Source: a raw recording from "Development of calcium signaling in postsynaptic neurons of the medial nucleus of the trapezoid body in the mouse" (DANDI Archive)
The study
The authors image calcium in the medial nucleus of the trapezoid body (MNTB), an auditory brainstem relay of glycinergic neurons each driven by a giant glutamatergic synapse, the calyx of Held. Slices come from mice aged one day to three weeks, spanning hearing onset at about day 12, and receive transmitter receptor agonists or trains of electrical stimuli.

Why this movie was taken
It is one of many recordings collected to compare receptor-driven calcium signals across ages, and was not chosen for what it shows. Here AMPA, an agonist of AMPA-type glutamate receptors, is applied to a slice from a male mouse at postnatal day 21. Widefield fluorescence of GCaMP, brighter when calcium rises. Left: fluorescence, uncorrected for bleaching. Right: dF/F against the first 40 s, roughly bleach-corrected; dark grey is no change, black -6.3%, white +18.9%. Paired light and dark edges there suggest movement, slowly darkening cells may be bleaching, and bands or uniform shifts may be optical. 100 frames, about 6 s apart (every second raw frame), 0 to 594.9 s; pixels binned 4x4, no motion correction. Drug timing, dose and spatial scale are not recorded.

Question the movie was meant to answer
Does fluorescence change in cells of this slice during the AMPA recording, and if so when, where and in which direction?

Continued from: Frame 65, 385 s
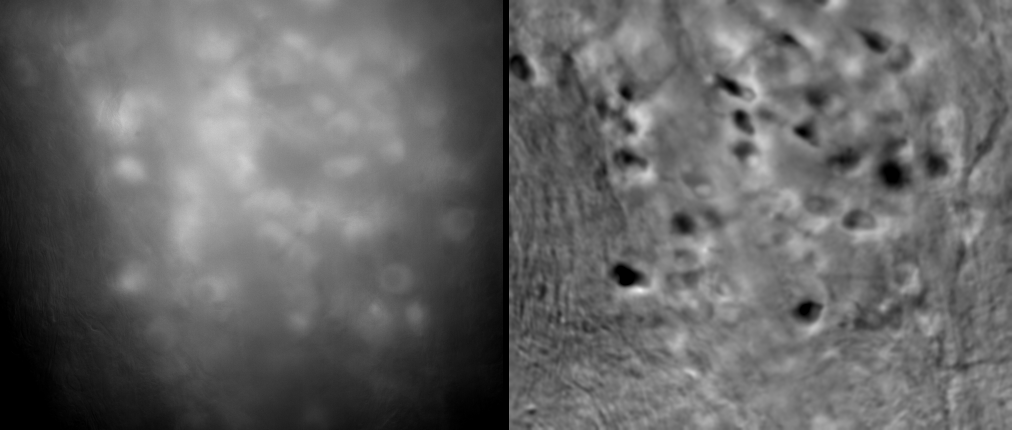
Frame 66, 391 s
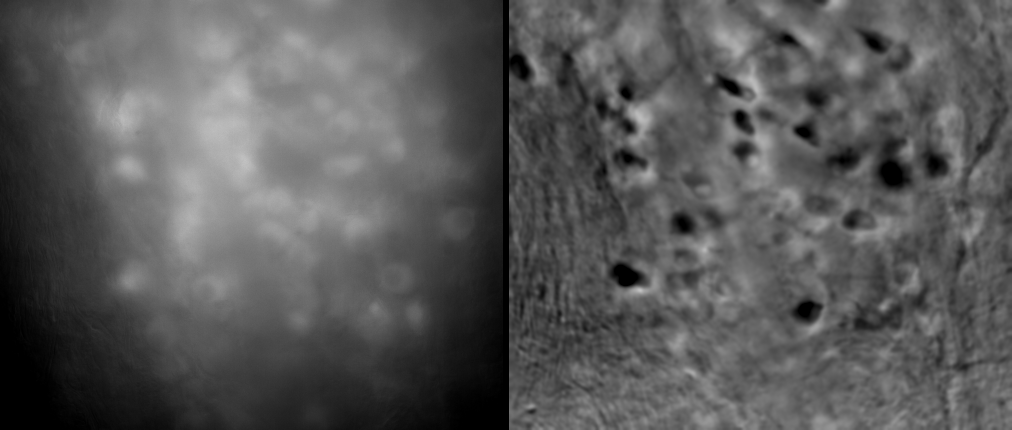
The neurons remain quiet, and no soma shows a calcium rise or fall of its own between 385 and 391 s. Somata, neuropil and fibre-rich tissue all darken together, reversing the lightening seen at 385 s. The faintly bright central cells keep much the same contrast with the gaps between them. Calcium extrusion confined to the neurons would have lowered that contrast, so this is probably another shared optical swing, and resting entry and clearance still appear balanced.

Several dark somata look blacker, but only about as much as the tissue around them. Most have a light edge that points to displacement. One in the lower central group has little visible light partner, so slow bleaching or a focus change may contribute there; this interval gives no sign that it is newly losing calcium or indicator. The abruptly dimmed neuron has not recovered, and its blurred rim again follows its surroundings.

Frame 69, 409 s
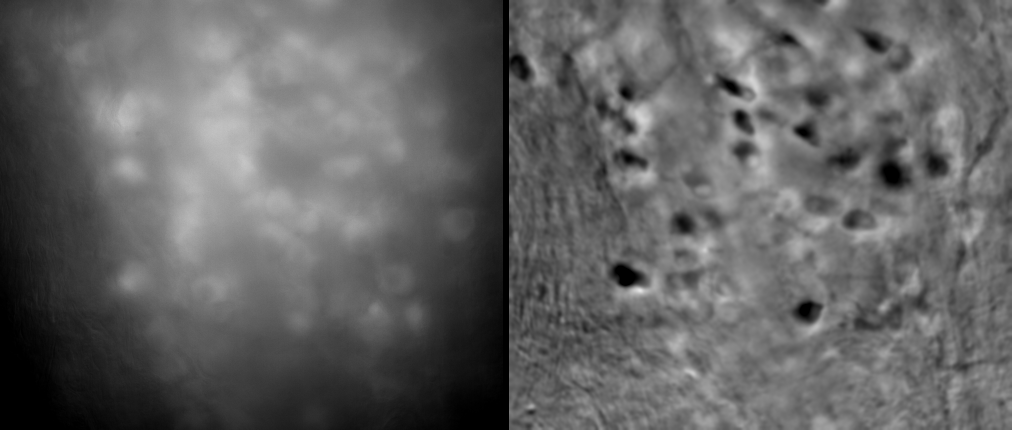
The neurons remain quiet between 391 and 409 s, with no soma raising or lowering its calcium independently of the tissue around it. Somata, neuropil and fibre-rich tissue stay dark or darken slightly at 397 s, then lighten together at 403 and 409 s. The pale cells above the abruptly dimmed neuron, and the faint ring-like cells below it, gain little over the gaps between them. Renewed AMPA-driven entry should favour the GCaMP-bearing somata, as it did near 174 s, so this is probably another reversible optical swing.

The dark soma in the lower central group keeps its shape and lightens slightly with its surroundings, so it shows no progressive loss of indicator or calcium. The abruptly dimmed neuron's core stays below the floor while only its blurred rim lightens, still consistent with lost GCaMP. The other neurons probably keep resting entry and extrusion in balance, though a very slow calcium drift would be hidden by these shared swings.

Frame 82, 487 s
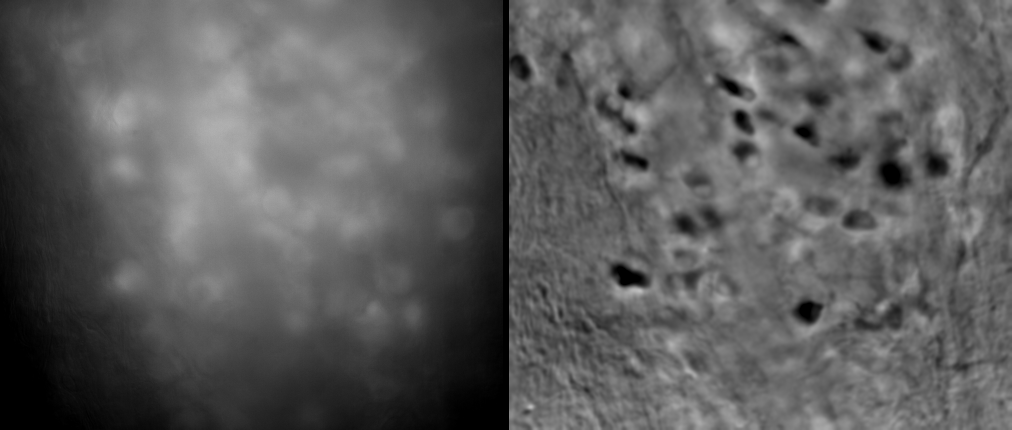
The neurons remain quiet from 409 to 487 s, with no new whole-cell calcium rise. The one gradual local change that stands out is in a pair of adjoining somata in the middle of the field, on the side toward the fibre-rich tissue: the fainter one darkens step by step and more than halves the difference from its partner. This takes over a minute, unlike the abrupt loss near 60 s, and shows no obvious light edge. It could be clearing a small calcium excess or slowly losing or bleaching indicator.

A focus change is more likely, because its partner becomes slightly less dark relative to the tissue, nearby somata lose some of their light edges, and across the field somata that were sharp at the start are now soft blurs while a few other outlines have come into view. The fibre-rich tissue also exchanges its upright striping for oblique texture, clearest from 463 s, which calcium in the neurons would not explain.

The abruptly dimmed neuron stays dark, still without recovery. Raw fluorescence fades broadly, probably mainly bleaching, while dF/F gives no sign of a matching population-wide calcium fall.

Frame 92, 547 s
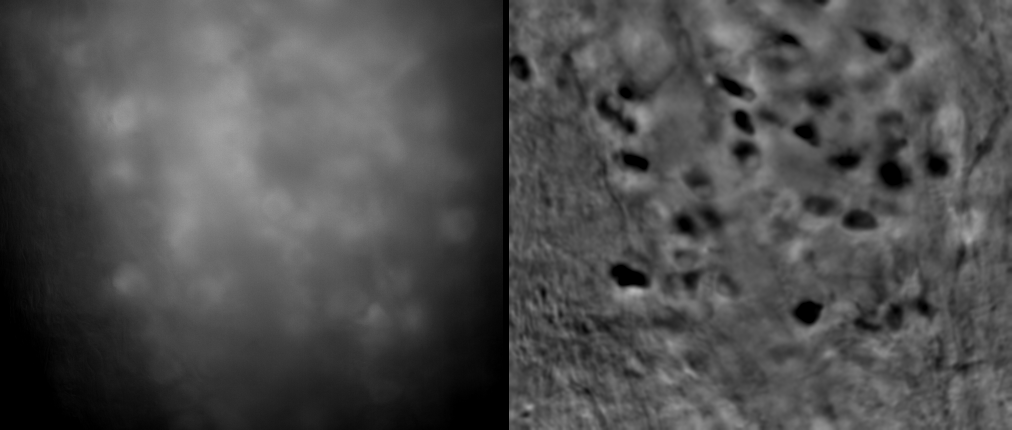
The neurons remain quiet through 547 s, with no new whole-cell calcium rise, but a few continue to lose signal locally. A soma near the lower edge of the cell field, close to the fibre-rich tissue, develops a dark patch that becomes clear by about 517 s and persists, while its raw fluorescence weakens. The dark soma in the lower central group also darkens over part of its body that had been paler, so my earlier view that it showed no progressive loss no longer holds.

These losses are slow and patchy. They could reflect falling calcium or fading indicator, but tissue movement or focus change is at least as likely, because other somata and the striped fibre tissue alter their edges too. The final broad darkening by 547 s crosses cells and neuropil, so it is probably optical and exaggerates both losses. The adjoining pair darkens mainly with it. The abruptly dimmed neuron still has not recovered.

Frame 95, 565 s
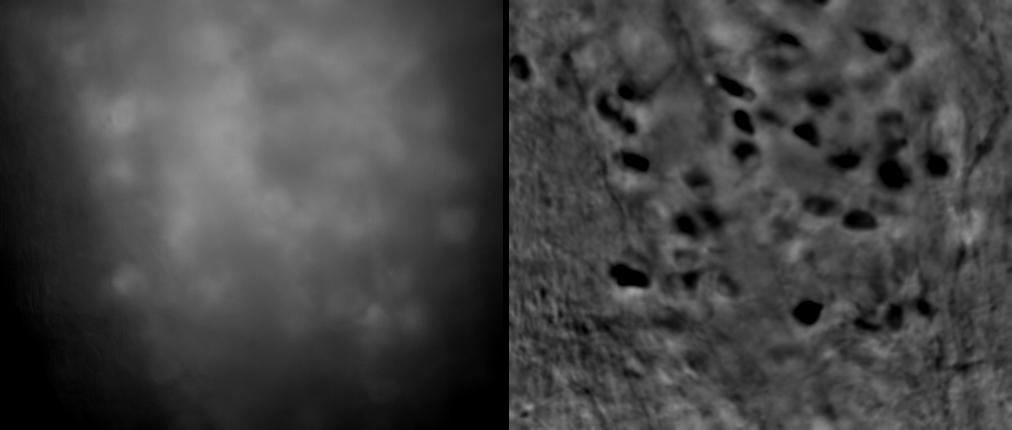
The neurons remain quiet from 547 to 565 s, and no soma raises or lowers its calcium independently of its surroundings. Cells, neuropil and fibre-rich tissue darken together at every step, by less than 2% in all, with no lightening between. The pale, ring-like central cells keep nearly the same contrast with the gaps between them. A fall this steady and this widely shared is more like residual bleaching or continuing loss of focus, perhaps with an optical part, than a population-wide fall in calcium.

The slow local losses do not visibly progress. The dark soma in the lower central group, the patchy soma near the lower edge and the adjoining pair keep their shapes and deepen only about as much as the background. Over 18 s, that cannot separate a stable low signal from a very slow decline. The abruptly dimmed neuron has still not recovered, and its rim again follows the surrounding tissue.

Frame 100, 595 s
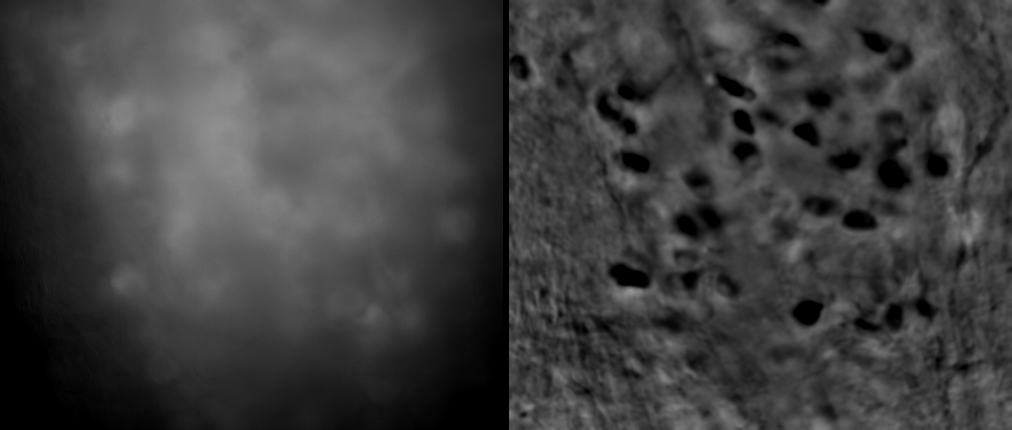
The neurons end the recording quiet, with no whole-cell calcium rise or independent fall between 565 and 595 s. The small darkening by the end is shared by somata and neuropil, and the three slow-loss sites do not visibly progress. The abruptly dimmed neuron has not recovered, more than eight minutes after its loss, still favouring lost indicator over a calcium dip.

Many compact somata are now dark throughout with little or no light edge. In raw fluorescence the cells that were sharp at the start have dissolved into the glow, while a few other outlines are now the clearest. The plane of focus has therefore probably moved through the cell layer, which together with bleaching would darken the original somata without any change in calcium; slow indicator loss and a lasting fall in calcium cannot be excluded.

The one population-wide calcium response in this movie therefore remains the rise near 168-180 s and its slow decline. It probably reflects AMPA-driven depolarization and calcium entry followed by clearance, but without the drug timing, desensitization and washout remain inseparable.

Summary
MNTB principal neurons are glycinergic relay cells that are normally driven by a calyx of Held. Applied AMPA bypasses that synapse. Receptor opening depolarizes the soma, calcium enters through voltage-gated channels and perhaps through GluA2-lacking receptors, and pumps, exchangers and buffers then clear it. In this three-week-old slice the neurons began quiet. One soma abruptly lost its GCaMP signal between about 48 and 66 s and never recovered, and another raised its calcium alone from about 108 s, peaked at 132-138 s and was back near its own baseline by about 192 s. About forty somata brightened together from 168 s and peaked at 174-180 s. Their excess over the surrounding tissue halved by about 198 s and had nearly settled by 240-276 s. A diffuse glow rose with them but peaked later, near 204 s. No second population rise followed. The initially bright somata later darkened, and by 595 s most of the raw contrast was gone. Focus drift and bleaching probably explain most of this, since other outlines came into view as these blurred, though lost indicator or lower calcium could contribute.

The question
The movie largely answers this. Fluorescence rises in many somata across the cell field between 168 and 180 s, typically by 2-3% and at most about 5% over the adjacent tissue, after allowing for lateral drift. The direction is upward, followed by a slow fall that is largely over by 240-276 s. Attribution to AMPA is probable: four other AMPA recordings of this dataset also brighten between about 140 and 200 s, and an electrically stimulated recording from the same mouse shows no comparable sustained rise. It is not proven, because the drug timing is unknown and there is no receptor blocker. The later dark somata at 391 and 595 s are real signal decreases at those positions, but the movie does not establish that calcium fell. True response size is underestimated by out-of-focus light, and the responding fraction is uncertain in a drifting focal plane.

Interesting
First, one neuron lost its signal within about 18 s, roughly a hundred seconds before the population response, after 48 s of steady brightness. Membrane failure with indicator leakage is my favoured reading, with moderate confidence, because a lasting fall from high calcium would look similar. A calcium-insensitive red fluorophore with a membrane-impermeant death dye would separate these.

Second, one neuron raised its calcium alone about a minute before the others, then declined through their response without joining it. It could be spontaneously active, stressed or reached early by the drug and then desensitized. Confidence is high for the rise and low for the cause. Longer baselines, repeated AMPA and an AMPA-receptor blocker would test this.

Third, several of the brightest somata gave no rise of their own even when followed through the drift, while others just as bright, and many faint ones, responded clearly. Resting brightness therefore does not predict the response. The silent cells might have high resting calcium that saturates the indicator, few working receptors or poor health; confidence is moderate for the difference and low for the cause. Ionophore calibration and a test depolarization of the same cells would separate these.

